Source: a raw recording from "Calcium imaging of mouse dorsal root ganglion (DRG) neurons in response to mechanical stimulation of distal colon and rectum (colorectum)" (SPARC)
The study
The authors image mouse dorsal root ganglia (T12 to S1) ex vivo, still connected to the colorectum, to characterise how colorectal sensory neurons respond to mechanical and chemical stimuli and where they lie.

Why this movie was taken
It is one of many recordings collected across ganglia, mice and stimuli, not chosen for what it shows, and may be uneventful. This is the S1 ganglion of a male mouse, 20.7 weeks, zymosan group. VGLUT2 sensory neurons express GCaMP6f (brighter when calcium rises); widefield. The file name indicates mucosal shear (fluid flow along the colorectal lining); onset times are not recorded. Only a small share of a ganglion's neurons serve the colon. Top panel: fluorescence, reduced in size. Bottom panel: same field, aligned, each spot's rise over baseline relative to its surroundings (black none, white 4%), lightly smoothed in space and time. It hides changes shared by the whole field; focus shifts, movement or debris can light it up, and rings or crescents during shifts are probably dust. 175 frames, 0 to 34.8 s, one in 12 of 2100 kept, so brief events can be missed. Scale not recorded; the record's pixel size and frame rate do not fit this file.

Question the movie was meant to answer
Do any neurons in this ganglion change their calcium signal during the recording with mucosal shear, and if so, which and when?

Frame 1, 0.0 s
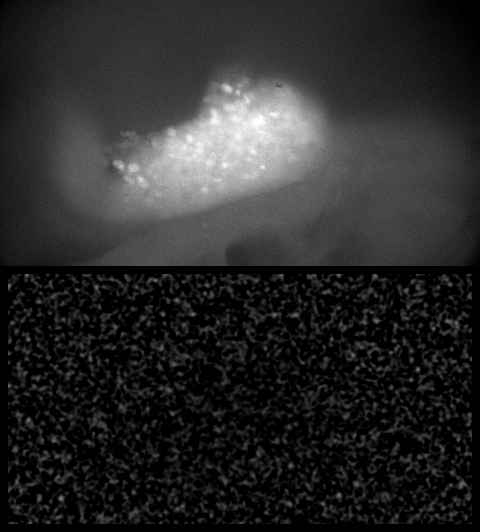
The S1 dorsal root ganglion holds the cell bodies of sensory neurons whose axons run to the periphery, a few of them through the pelvic nerve to the colorectum, and centrally to the spinal cord. In colorectal afferents generally, deformation of the lining opens mechanically gated channels in the endings; if the depolarisation triggers spikes, these travel to the ganglion and invade the soma, where voltage-gated channels admit calcium. GCaMP6f in VGLUT2 neurons reports that entry. In somata of this kind of preparation a single spike usually gives a rise of more than 3%, which returns to baseline within 1 to 2 s (PMC6513768). Fluid shear along the mucosa should favour endings near the epithelium, and the zymosan treatment, if it inflamed the colon, could have sensitised them, though one recording cannot test that.

At the start the ganglion appears quiet. Many round somata stand out along its edge and across its body against a diffuse glow from out-of-focus neurons and neuropil. Their brightness probably reflects differences in GCaMP6f expression, depth and resting calcium, so a bright cell is not necessarily a firing one. The relative-change map shows only fine grain, weaker over the bright ganglion than outside it, as photon noise would be, and no soma-sized rise. Any responding colonic neuron should emerge as a compact spot on the ganglion.

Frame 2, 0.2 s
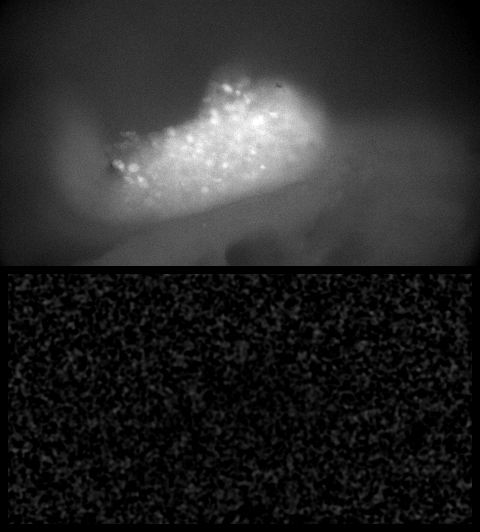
The S1 neurons stay at rest over this fifth of a second: no soma gains calcium relative to its surroundings, and the same cells along the ganglion's edge and across its body keep the brightness they had at the start. The grain in the relative-change map has dimmed everywhere, including outside the ganglion where there are no neurons, so it reflects how the frames are averaged in time, probably with fewer neighbours at the very first frame, rather than any loss of activity.

With GCaMP6f, a burst of spikes reaching a soma in focus would probably have begun to show within this interval, so either the shear has not started or its afferents have not fired enough to be seen. A single spike in a deep or dim neuron could still be lost in the out-of-focus glow.

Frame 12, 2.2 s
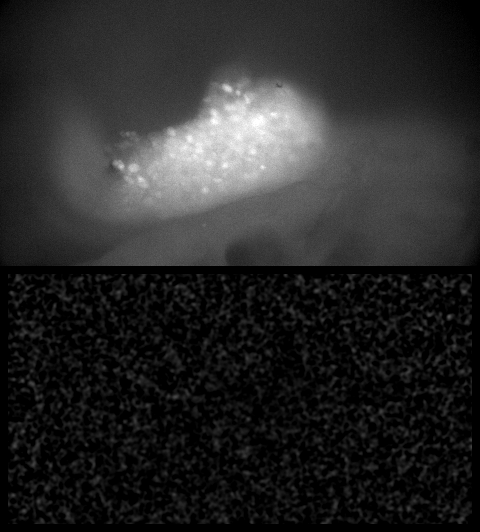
The S1 neurons remain quiet through the first two seconds. No soma brightens and holds above its neighbours, and the relative-change map carries only grain that reshuffles from frame to frame, no stronger over the ganglion than over the tissue around it.

This silence is what resting sensory neurons usually show. Their somata sit off the main conduction path, receive almost no synaptic input, and mostly fire only when their peripheral endings are driven, although inflammation can give some of them ongoing discharge. If zymosan has done so here, no burst large enough to detect appears in this stretch. Slow, steady firing could still be hidden, because it would raise a cell's baseline rather than produce a distinct rise. Without an onset time, these two seconds cannot separate a pre-stimulus period from shear that fails to recruit visible neurons, but they do provide a quiet reference for later changes.

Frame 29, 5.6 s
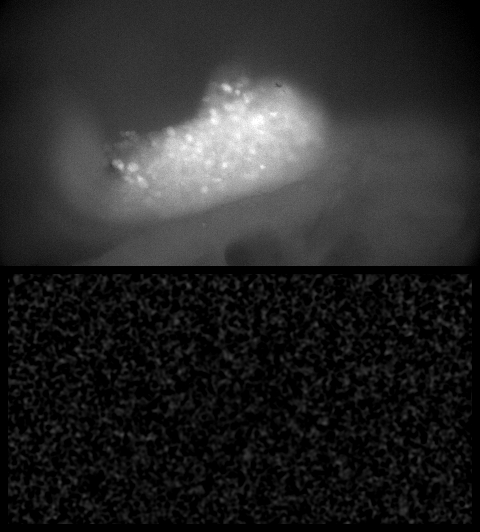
The S1 neurons show no convincing response through 5.6 s, but the preparation itself moves. At 4.8 s the ganglion shifts in one step, by less than a tenth of a soma's width, and then stays displaced. Another shear recording of this same ganglion shifts in the same way at 4.6 s, so the step probably marks fluid starting to load the colorectum and tugging on the attached nerve, although no onset was logged. No compact spot flashes on with it.

A broad, faint rise comes and goes near the lower margin of the ganglion from about 2.2 s, already before the step. It is about 1% or less and wider than most somata here, so it could be a deep, blurred neuron with slowly varying calcium or only out-of-focus glow. The brightest somata on the upper border leave weak traces in the map after the step, which a small displacement of sharp, bright cells would produce.

A sustained discharge would probably have stood out, because calcium admitted by successive spikes adds up in the soma faster than it is cleared. If flow has begun, any shear-sensitive afferents among the visible cells are not yet firing enough to detect; a weak, brief response between sampled frames could still be missed.

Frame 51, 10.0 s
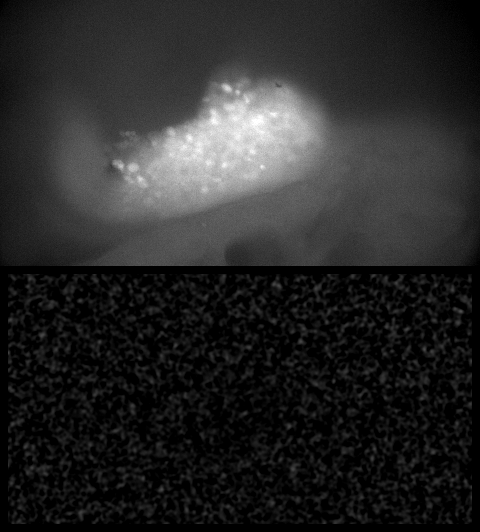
The S1 neurons show no compact calcium response through 10.0 s. The broad patch near the lower margin is clearest at 7.0 to 7.4 s, at roughly 1%, then weakens and has sunk into the grain by about 9 s. A fluctuation this slow, small and blurred could come from a deep soma whose calcium varies a little, but it has no sharp onset and cannot be called a response. The fainter flecks beyond the ganglion do not last, so they are not neuronal.

The ganglion stays in the position it took at 4.8 s. If that step was the start of flow, about five seconds of shear have passed without a detectable discharge. Rapidly adapting afferents, which in other preparations fire mainly at the onset of a mechanical stimulus, could have given a weak burst that was missed between sampled frames, whereas slowly adapting ones would usually have kept calcium raised long enough to be seen. Because few S1 neurons serve the colon, and shear probably excites only some of those, silence in most visible cells is expected.

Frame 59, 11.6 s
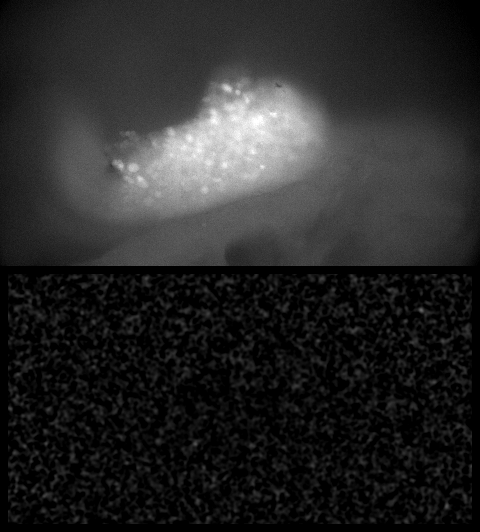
The S1 neurons still show no convincing calcium response through 11.6 s. The somata along the ganglion's edge and across its body hold their brightness, and the relative-change map keeps reshuffling without a spot that persists at any cell. One faint fleck lies over the lower part of the ganglion in the latest frame, but it has no clear precursor and is no stronger than another beyond the ganglion, where no neurons are evident. I therefore read it as noise unless it grows or lasts.

A neuron beginning to fire could look this weak at first, because a spike or two admits little calcium into a large soma and out-of-focus glow dilutes the fractional rise. Continued firing would build the signal over the next few tenths of a second, whereas noise should vanish. For now, there is no sign that shear has recruited a visible neuron.

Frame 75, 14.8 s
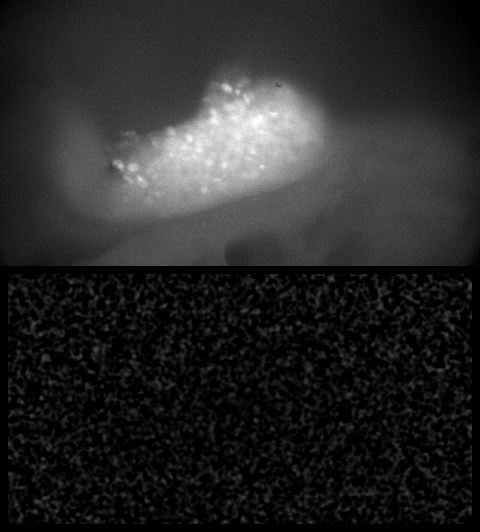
The S1 neurons remain quiet through 14.8 s. The faint fleck over the lower ganglion at 11.6 s lasted only about half a second and did not grow. One or two spikes in a dim cell would look like that, but so would noise, and it needs to recur at the same place to count. No soma-sized spot has replaced it, and the relative-change map keeps reshuffling, with its somewhat stronger patches lying mostly beyond the ganglion.

The somata stay as sharp as at the start, so focus has held and a loss of focus is not hiding responses.

Three more seconds without a sustained rise make prolonged firing in the visible, well-focused neurons unlikely over this stretch. If shear began with the small shift at 4.8 s, its afferents may be slow to respond or lie elsewhere, in deeper cells or in other ganglia. In a similar preparation, 90.8% of the lumbosacral colorectal afferents recorded were in L6 and only 8.3% in S1 (PMC6513768).

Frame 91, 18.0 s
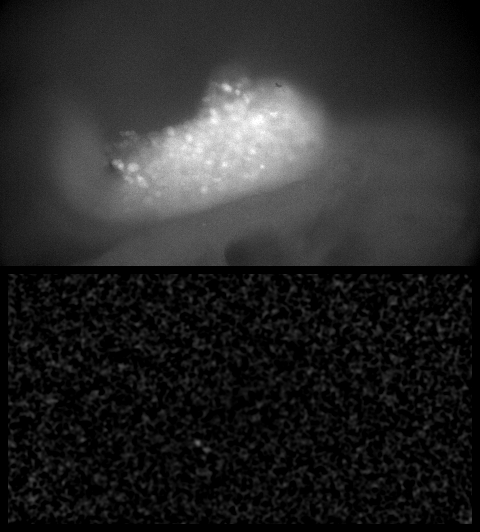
Several S1 neurons may have gained a little calcium, but no strong or sustained discharge appears yet. A compact spot stays in place from 15.2 to 16.0 s on a visible bright soma in the body of the ganglion, where the raw fluorescence also rises by about 1 to 1.5% before falling back. That location and duration would suit a few spikes followed by calcium clearance.

Lower in the ganglion, two adjacent sites brighten around 17.6 to 18.0 s, and the broad patch near the lower margin returns at 17.2 to 17.8 s. One of the two, strongest at 18.0 s, lies where the brief fleck appeared at 11.6 s, so it now has a precursor at the same place. The other is where a neuron fires strongly in a distension recording of this ganglion, so it too is probably a cell. Neither stands out in the raw image, which suggests dim or deep somata.

The ganglion makes no new step at this time, so a sudden movement does not explain the rises. Their near coincidence could reflect chance, shared input, or a small local change in the tissue. If shear is driving them, they should grow or recur. Most visible neurons stay quiet.

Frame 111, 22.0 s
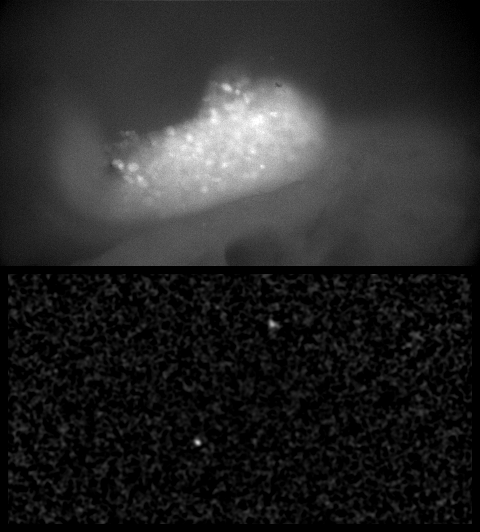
One neuron in the lower body of the S1 ganglion is now probably responding. Of the two adjacent sites seen at 18.0 s, one fades to near the grain between 18.6 and 19.6 s without fully returning to baseline, climbs again from 20.0 s and by 22.0 s is about 3% brighter than its surroundings. A fixed position and a build-up over seconds suit repeated spiking at a slowly increasing rate, with each spike's calcium entering the soma before the last has been cleared. The cell is hard to pick out in the raw image, so it is probably dim or deep, with out-of-focus glow diluting its signal. Its neighbours show no matching rise and the ganglion stays sharp and almost still, which argues against a focus shift.

The other bright spot is not neuronal: it drifts from outside the tissue toward the ganglion's upper edge, as floating debris would.

If the small shift at 4.8 s was the start of flow, this cell began more than ten seconds later, too slowly for a simple onset response. A delayed or secondary effect of shear and spontaneous discharge both remain possible. The remaining visible neurons stay quiet.

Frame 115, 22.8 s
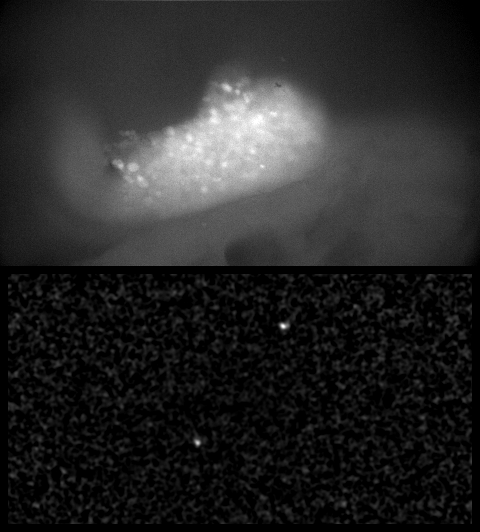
The neuron in the lower body of the ganglion is probably still firing. Its calcium signal stays raised at the same fixed spot in every frame from 22.0 to 22.8 s, a little weaker than at 22.0 s but without returning to baseline. The rise has now been seen for almost three seconds, longer than GCaMP6f normally takes to clear after a brief burst, so continuing spikes are probably replacing calcium as the soma's pumps and buffers remove it. The slight weakening could reflect a slowing discharge, as in an adapting afferent, but it is close to the frame-to-frame variation.

No other soma joins it. The brighter upper spot slides steadily sideways and matches a faint speck just outside the ganglion, which strengthens the debris reading. Its movement shows that the bath fluid is flowing, but says nothing about flow inside the colorectum. One sustained responder would fit a slowly adapting, shear-sensitive afferent, though ongoing spontaneous firing would look the same.

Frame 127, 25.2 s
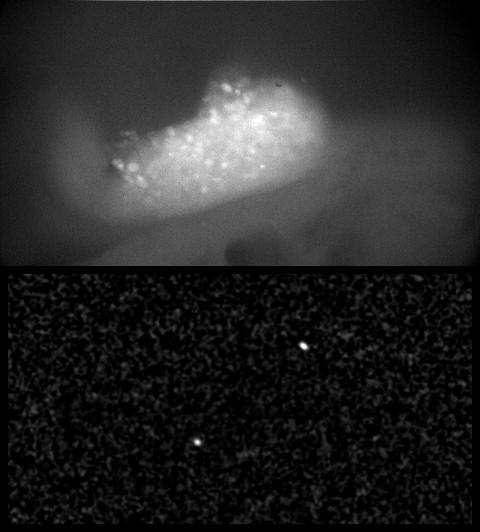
The neuron in the lower body of the S1 ganglion probably keeps firing and is now at its strongest, about 4% above its surroundings from 23 to 25.2 s. The slight weakening at 22.8 s has not continued, so there is no evidence of adaptation yet. The rise has lasted more than five seconds, which suits a soma where calcium entry with each spike roughly balances extrusion and buffering, as in a tonically firing afferent. The same site also rises by about 2% for several seconds in another shear recording of this ganglion. A fixed cell explains that better than a particle that happened to settle here.

The broad patch near the lower margin has returned, faintly from about 22.4 s and more steadily from 24.0 s, at roughly 1%. It is wider than a typical soma here and could be a deeper neuron blurred by scatter, or a slow change in the tissue. Any recruitment is sparse among visible cells. The stronger upper spot keeps moving along the ganglion's outer edge and changes its long axis, as a tumbling particle would.

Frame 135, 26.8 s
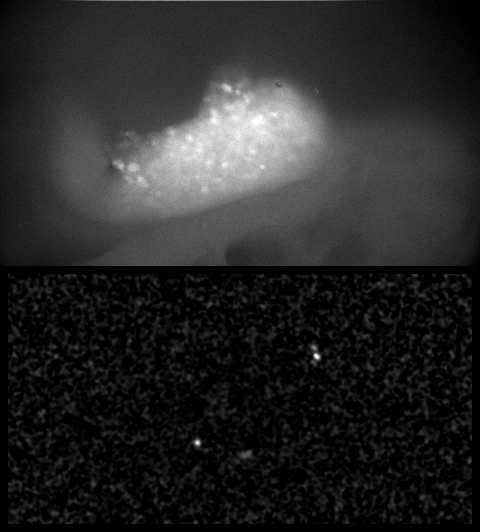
A neuron in the body of the ganglion probably fires a brief burst or single spike, while the first neuron keeps its raised calcium. A compact spot appears faintly at 26.0 s, reaches about 2% at 26.2 to 26.4 s and is back in the grain by 26.8 s. That quick rise and fall is what GCaMP6f shows after one or a few spikes, and it starts before the tissue moves. In a distension recording of this same field the same spot gives a similar flash within the first second or so, which supports a cell that can fire without sustained drive.

The broad patch near the lower margin is at its clearest from 26.2 to 26.8 s, near 1.5%. Its blurred outline suits a deeper soma whose light scatters before reaching the surface, though a local tissue change could also produce it. The first neuron's signal dips around 25.8 to 26.2 s and partly recovers by 26.8 s, perhaps from irregular firing.

At 26.6 s the ganglion starts to slide back toward the position it left at 4.8 s, so flow has probably just stopped. The drifting particle elongates into two lobes as it rounds the ganglion's end, again like tumbling debris.

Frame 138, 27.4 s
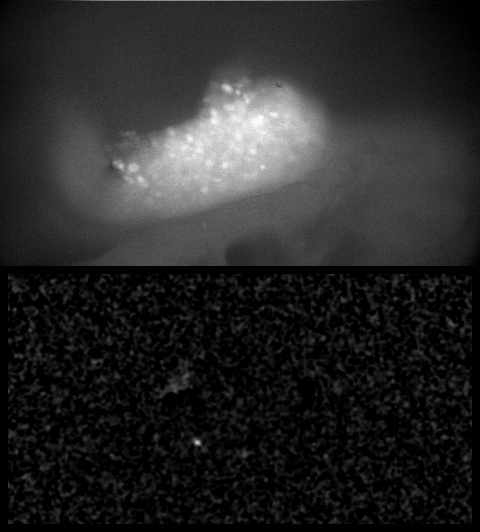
The ganglion is settling back toward its original position, and the first neuron in its lower body still holds raised calcium, though less than at its peak of about 4%. The return began at 26.6 s, about 22 s after the step at 4.8 s. Paired shifts with nearly the same spacing appear in another shear recording of this ganglion and in one from an L6 ganglion, so they probably mark flow going on and off, although the times were not recorded. On that reading the neuron's discharge has outlasted the stimulus so far.

The broad patch near the lower margin falls from its peak at 26.2 to 26.8 s to roughly two thirds by 27.4 s but does not disappear. That is not a clean decay after a burst, and it remains unconfirmed as a neuron.

A broader, streaked patch emerges along the ganglion's upper border at 27.2 to 27.4 s, with a dark area beside it. Tissue moving at a bright edge or a floating particle could cause this; a neuron firing would be compact. The drifting particle fades out beside the ganglion's end.

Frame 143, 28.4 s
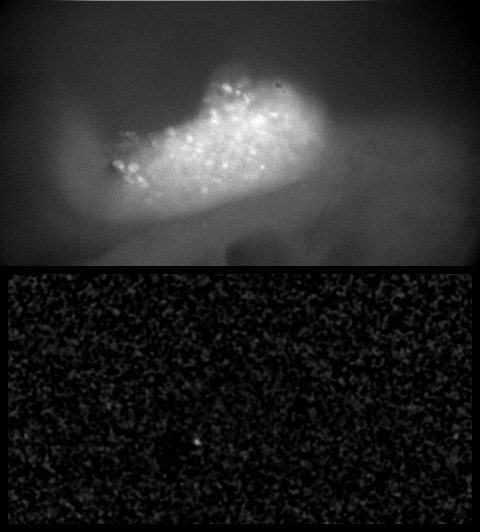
The first neuron in the lower body of the S1 ganglion probably keeps firing, but more slowly: its calcium signal holds at the same spot in every frame to 28.4 s, at about 2.5% instead of the earlier 4%. The fall is gradual, over two to three seconds, and began before the tissue moved back at 26.6 s. The similar shift at 4.8 s left this site's signal unchanged, so displacement alone probably does not account for it. A lower spike rate, with extrusion gaining on entry, fits better. If flow ended near 26.6 s, the cell should be losing its drive, but it does not switch off.

The broad patch near the lower margin lingers at under half to two thirds of its peak, too faint and wide to call a discharge.

The streaked patch at the upper border fades by 28.0 s while the dark area travels down across the ganglion, passing beside the first neuron and weakening below it. A floating particle could shade the somata beneath it, so this dimming is not calcium loss. The first neuron's signal preceded this shadow and outlasts its closest approach, so the shadow did not create it.

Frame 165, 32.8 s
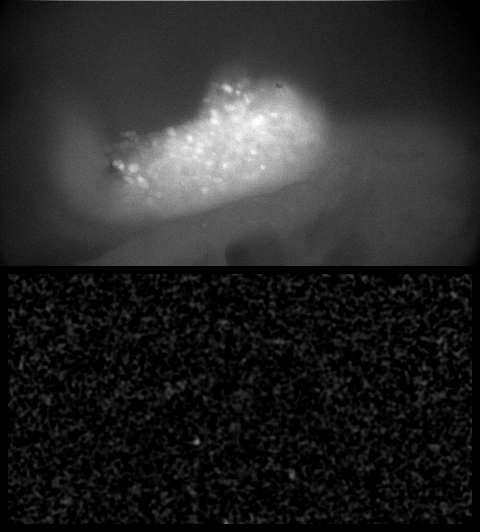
Two S1 neurons are probably active in this stretch. The first, in the lower body, holds about half its peak signal: roughly 2% at 29 to 30 s, a small recovery to about 2.5% near 31 s, then a fall to under 2% by 32.8 s. GCaMP6f clears within 1 to 2 s in these somata once spiking stops (PMC6513768), so calcium still raised six seconds after flow probably ended implies continuing, slower entry. This could be an after-discharge, or activity never tied to the flow.

The second, in the body of the ganglion, flashes again at the spot that lit at 26.2 s. Its raw fluorescence rises by almost 2% at 32.4 s, is lower at 32.8 s and is back to baseline at 33.0 s. A repeat at one place with the same short time course fits a spike or two in one cell, admitting a small pulse of calcium that is quickly cleared. The event is weak in the map, so it is less certain than the first neuron.

The broad patch near the lower margin lasts until about 30 s and is absent afterwards. The new patch lies just outside the ganglion and drifts steadily away from it between 30.6 and 32.8 s, so it is probably debris.

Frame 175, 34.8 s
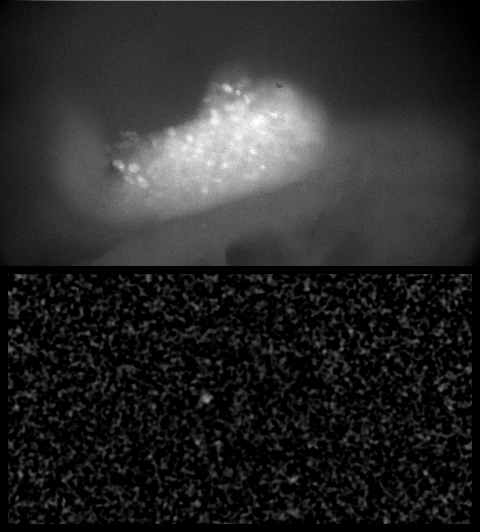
The first neuron in the lower body of the S1 ganglion is close to resting calcium but has probably not quite reached it. Its signal falls from about 1.6% at 33 to 34 s to about 1% over the last second, still faintly visible at the same spot in most frames. The fall from the 4% peak near 24 to 26 s has taken almost ten seconds, much slower than GCaMP6f clears when spiking stops, so the discharge probably thinned out gradually. A slow calcium process inside the cell could look the same.

The second neuron, in the body of the ganglion, flashes for a third time. At 34.8 s a compact spot of about 2.5% stands out at the place that lit at 26.2 and 32.4 s. The last frame's map is grainier, but this is the strongest spot on the ganglion and the raw fluorescence rises too. Three brief, well-separated rises at one place fit sparse single spikes or short bursts, although the recording ends before this one's decay can be seen.

The broad patch near the lower margin returns faintly at 33.6 to 34.4 s, and the patch outside the ganglion creeps on. If flow ran between the two shifts at 4.8 and 26.6 s, the neurons' activity follows neither its start nor its end closely.

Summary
S1 sensory neurons carry signals from peripheral endings to the spinal cord. When spikes invade a soma, voltage-gated channels admit calcium and GCaMP6f brightens; pumps and buffers then restore rest. The ganglion shifted slightly in one step at 4.8 s and slid back from 26.6 s. Similar paired shifts, 22 to 23 s apart, occur in two other shear recordings, so flow probably ran between them. Visible neurons gave no convincing response until a bright soma rose briefly at 15.2 to 16.0 s. One neuron in the lower body, faintly lit at 11.6 and 18.0 s, built up from 20.0 s to about 4% at 23 to 26 s, declined to about 2 to 2.5% by 28 to 31 s, and was near 1% at the end. A second neuron, in the body of the ganglion, flashed at 26.2, 32.4 and 34.8 s. A broad patch near the lower margin came and went and remains unconfirmed. Particles explain the moving patches.

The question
Yes for a calcium change, not for its cause. The neuron in the lower body probably changed from about 18 s, most strongly at 23 to 26 s, and had not fully recovered at 34.8 s. The frames at 10.0 s and 25.2 s show it absent and present. The same site also rises in another shear recording of this ganglion, which favours a cell over debris. A second neuron probably fired briefly three times, at 26.2, 32.4 and 34.8 s; its first and last events are clearest. The 15.2 to 16.0 s event is a weaker candidate. If the shifts mark the flow, the first neuron began more than ten seconds after flow started and outlasted its end, and two of the second neuron's three events came after flow stopped. Shear is therefore not shown to be the cause.

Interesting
1. The first neuron rose over about six seconds and declined over almost ten, whereas GCaMP6f clears within 1 to 2 s in these somata (PMC6513768). In the other shear recording it rose from about 10 s and faded by about 20 s, while the tissue was still displaced. Gradually changing spontaneous firing, a delayed effect of shear, or slow calcium release inside the cell could explain this. Confident of the time course, unsure of its cause. Repeated, timed shear with teased-fibre or patch recording would show whether spikes follow flow.

2. The second neuron's flashes last about half a second, and the same site flashes once in the first second or so of a distension recording. That could be sparse spontaneous spiking, which inflammation can promote. Fairly sure it is one cell, since three events share a place; unsure of its drive. Full-rate traces, no-stimulus recordings and saline-treated mice would test it.

3. Three nearby sites in the lower ganglion brightened within about a second at 17.2 to 18.0 s, but only one went on to a strong sustained rise. In other studies, neuron-to-neuron interactions through gap junctions involving satellite glia increase after inflammation (reviewed in PMC9916822). That link is a guess, since chance or a small tissue change could explain the timing. Gap-junction blockers and full-rate traces would test it.

